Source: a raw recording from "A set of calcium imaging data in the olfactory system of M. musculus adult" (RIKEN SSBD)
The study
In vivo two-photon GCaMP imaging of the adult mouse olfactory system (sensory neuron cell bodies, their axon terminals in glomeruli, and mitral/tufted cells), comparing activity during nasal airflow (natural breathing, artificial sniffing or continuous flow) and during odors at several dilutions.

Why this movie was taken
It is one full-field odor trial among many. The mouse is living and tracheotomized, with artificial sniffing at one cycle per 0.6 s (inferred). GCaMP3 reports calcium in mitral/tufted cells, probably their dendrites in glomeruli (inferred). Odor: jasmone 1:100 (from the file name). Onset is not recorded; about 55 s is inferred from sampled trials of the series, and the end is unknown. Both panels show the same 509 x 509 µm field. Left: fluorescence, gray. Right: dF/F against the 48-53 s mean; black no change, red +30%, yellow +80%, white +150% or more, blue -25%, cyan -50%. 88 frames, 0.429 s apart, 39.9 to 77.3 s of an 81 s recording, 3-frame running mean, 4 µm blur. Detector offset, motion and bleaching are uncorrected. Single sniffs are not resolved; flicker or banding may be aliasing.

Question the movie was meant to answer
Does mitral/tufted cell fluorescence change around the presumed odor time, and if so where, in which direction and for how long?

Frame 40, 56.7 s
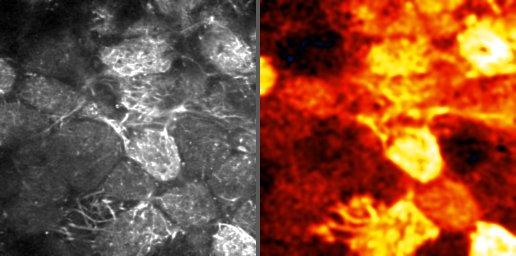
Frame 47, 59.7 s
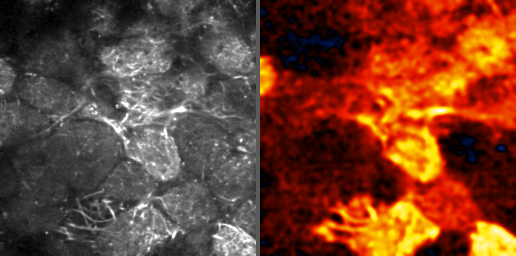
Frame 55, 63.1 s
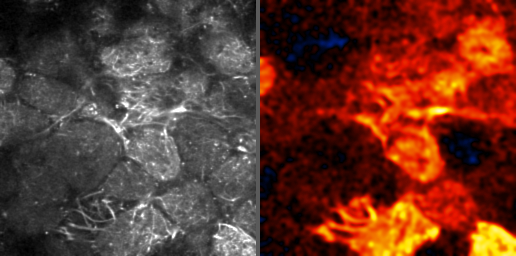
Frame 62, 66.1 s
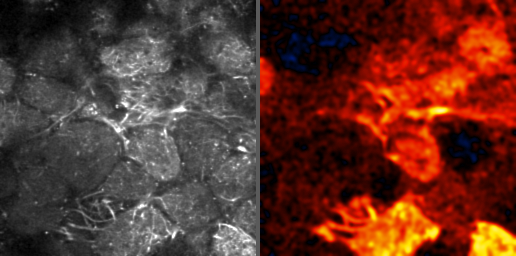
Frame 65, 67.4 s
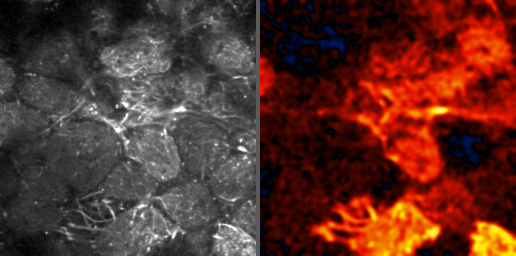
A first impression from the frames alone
A neighbour that dips during the odor turns slightly positive afterward, opposite in sign to the responders. The frames show patches of this territory below reference from about 56.7 to 67.4 s, while the angular glomerulus next to it is excited. From 68.7 s the territory becomes weakly raised. It is clear as a whole bordered area at 71.3, 73.0 and 75.2 s, while the angular glomerulus is below reference. The dip has been compared with excitation, but the later rise was treated as wandering. Together they look like suppression followed by release or rebound, inverted relative to the neighbour. Lateral inhibition through juxtaglomerular or granule cells is established for the bulb and could produce this. That it does so here is inference. The rise is only a few percent, similar to pre-odor wandering.

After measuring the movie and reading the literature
One weakly dimmed glomerulus brightens when odor stops
In three of three trials of one mouse and one odor, a glomerulus next to a strongly excited one brightened by a few percent as the odor ended; its centre had been slightly dimmed late in the odor, but the dimming was clear over the whole core in only two of the three trials.

Missing first: there is no blank trial, second focal plane, other odor, other animal or receptor block, so neither a neural origin nor a circuit can be proved. The one mechanistic test that could be run, whether the rise scales with the dip, went against rebound: the trial with the smallest dip has the largest late rise (n=3).

What is seen concerns one glomerular territory in three trials. Most glomeruli brighten strongly to jasmone and then fall slightly below their starting level. The core of the territory right of the angular glomerulus steps up as the odor ends, by 3.7, 6.2 and 5.4%, in 3 of 3 trials; in the main movie this barely exceeds the largest pre-odor step. It then stays about 2-3% above the 48-53 s reference in 3 of 3 trials and fades by about 77 s. Contrast of fine structure, which ignores smooth haze, also steps up in 3 of 3. Between trials the pattern of weak areas just after odor correlates at 0.68-0.78, against about zero before it.

The dip is weaker. A central region defined on two trials dips and then rises in the third, 3 of 3. The whole core dips in only 2 of 3, as does its fine structure, and blind tiling of the field finds no tile that dips and then rises in all trials. The first reader's start time is also wrong: the core first brightens by about 5% and reaches reference only near 59 s.

Could processing make this? Frame averaging blurs timing but cannot create a seven-second rise. The choice of reference matters: the late rise in Jasmone_6 falls to 0.8% against an earlier window, and linear extrapolation of pre-odor trends leaves 2 of 3 positive. In-plane drift is at most 0.3 px. Light from the angular glomerulus cannot explain the rise, because that neighbour is then below reference. Axial motion remains possible.

Suppression released with a small overshoot is the likeliest reading, at about 50%. An OFF response without suppression is the main rival. Lateral inhibition is untested, and PMC8059884 ties mitral/tufted suppression mostly to reduced glutamate drive.

The nearest known result is PMC3578271: inhibited glomerular regions, and rebound firing after odor in 4 of 7 inhibited juxtaglomerular neurons. What remains new is a single bordered example in mitral/tufted GCaMP3 signal. The source paper was not found (record only), so whether it plots this is unknown.

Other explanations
1. OFF response or late weak excitation without preceding suppression: 27%. For: Jasmone_4 has no core dip yet the largest late rise; a distant upper-left glomerulus, not below reference as a whole, is +5.0/+4.4/+3.8% at 68.6-70.6 s and ends by about 71 s; the bright body beside the territory rises +18 to +27%. Against: the held-out central region dips in 3 of 3.
2. Axial movement or focus shift locked to odor: 15%. For: reproducible across trials; lateral drift and structural correlation shift during odor; no second plane exists to test it. Against: step reverses in about 1 s while lateral drift persists; puncta and neuropil both rise.
3. Blood-volume change: 6%. For: slow responder undershoot. Against: local, onset within about 1 s (inference).
4. Baseline wandering: 2%. For: Jasmone_4 step barely exceeds its null; reference dependence. Against: 0.68-0.78 repeatability versus about 0 before odor.

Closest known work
Nearest, opened: PMC3578271. In mouse olfactory bulb in vivo, 11% of 91 responding glomerular regions were INHIBITED and 2% OFF; 4 of 7 recorded inhibited juxtaglomerular neurons fired above prestimulus level after the odor. Same: suppression then rebound. Differs: synthetic dyes, juxtaglomerular cells, 2 s pulses, rebound in spikes. Left as new here: only a single glomerular territory in mitral/tufted GCaMP3 signal, with a several-second raised level after a roughly 12 s odor.
PMC8059884 (opened): suppressed mitral/tufted responses are sparse and usually accompany reduced glutamate drive; little evidence for lateral or feedforward inhibition. Counts against the proposed mechanism; no rebound in passages read.
PMC11908152 (opened): suppressed mitral/tufted glomeruli, suppression grows with excitation; awake, concentration series; no rebound in passages read.
PMC4219419 (opened): occasional mitral OFF responses, none detected in almost 1000 external tufted cell-odor pairs; cells, not glomerular territories.
PMC6397952 (opened): mitral/tufted spike responses to concentration decrements.
PMC3610170 (opened): mitral/tufted glomerular imaging; no match in passages read.
PMC8275716 (opened): inhibitory and excitatory mitral/tufted calcium signals; no rebound in passages read.

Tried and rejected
In-plane motion (no change). Bleaching (wrong sign). Spill from the angular glomerulus as the cause of the late rise (wrong sign; it may explain the positive rim and early rise). A general rule that dipping areas rebound: weak, -0.26 to -0.45 just after odor and -0.07 to -0.36 later, and 0 of 90 blind tiles. Rise scaling with dip: not found, n=3. Upper-left glomerulus as a second example: patchy dip, no dip as a whole ROI, brief bump. Linear trend extrapolation: reported as adverse, judged unstable because it sends two trials in opposite directions.

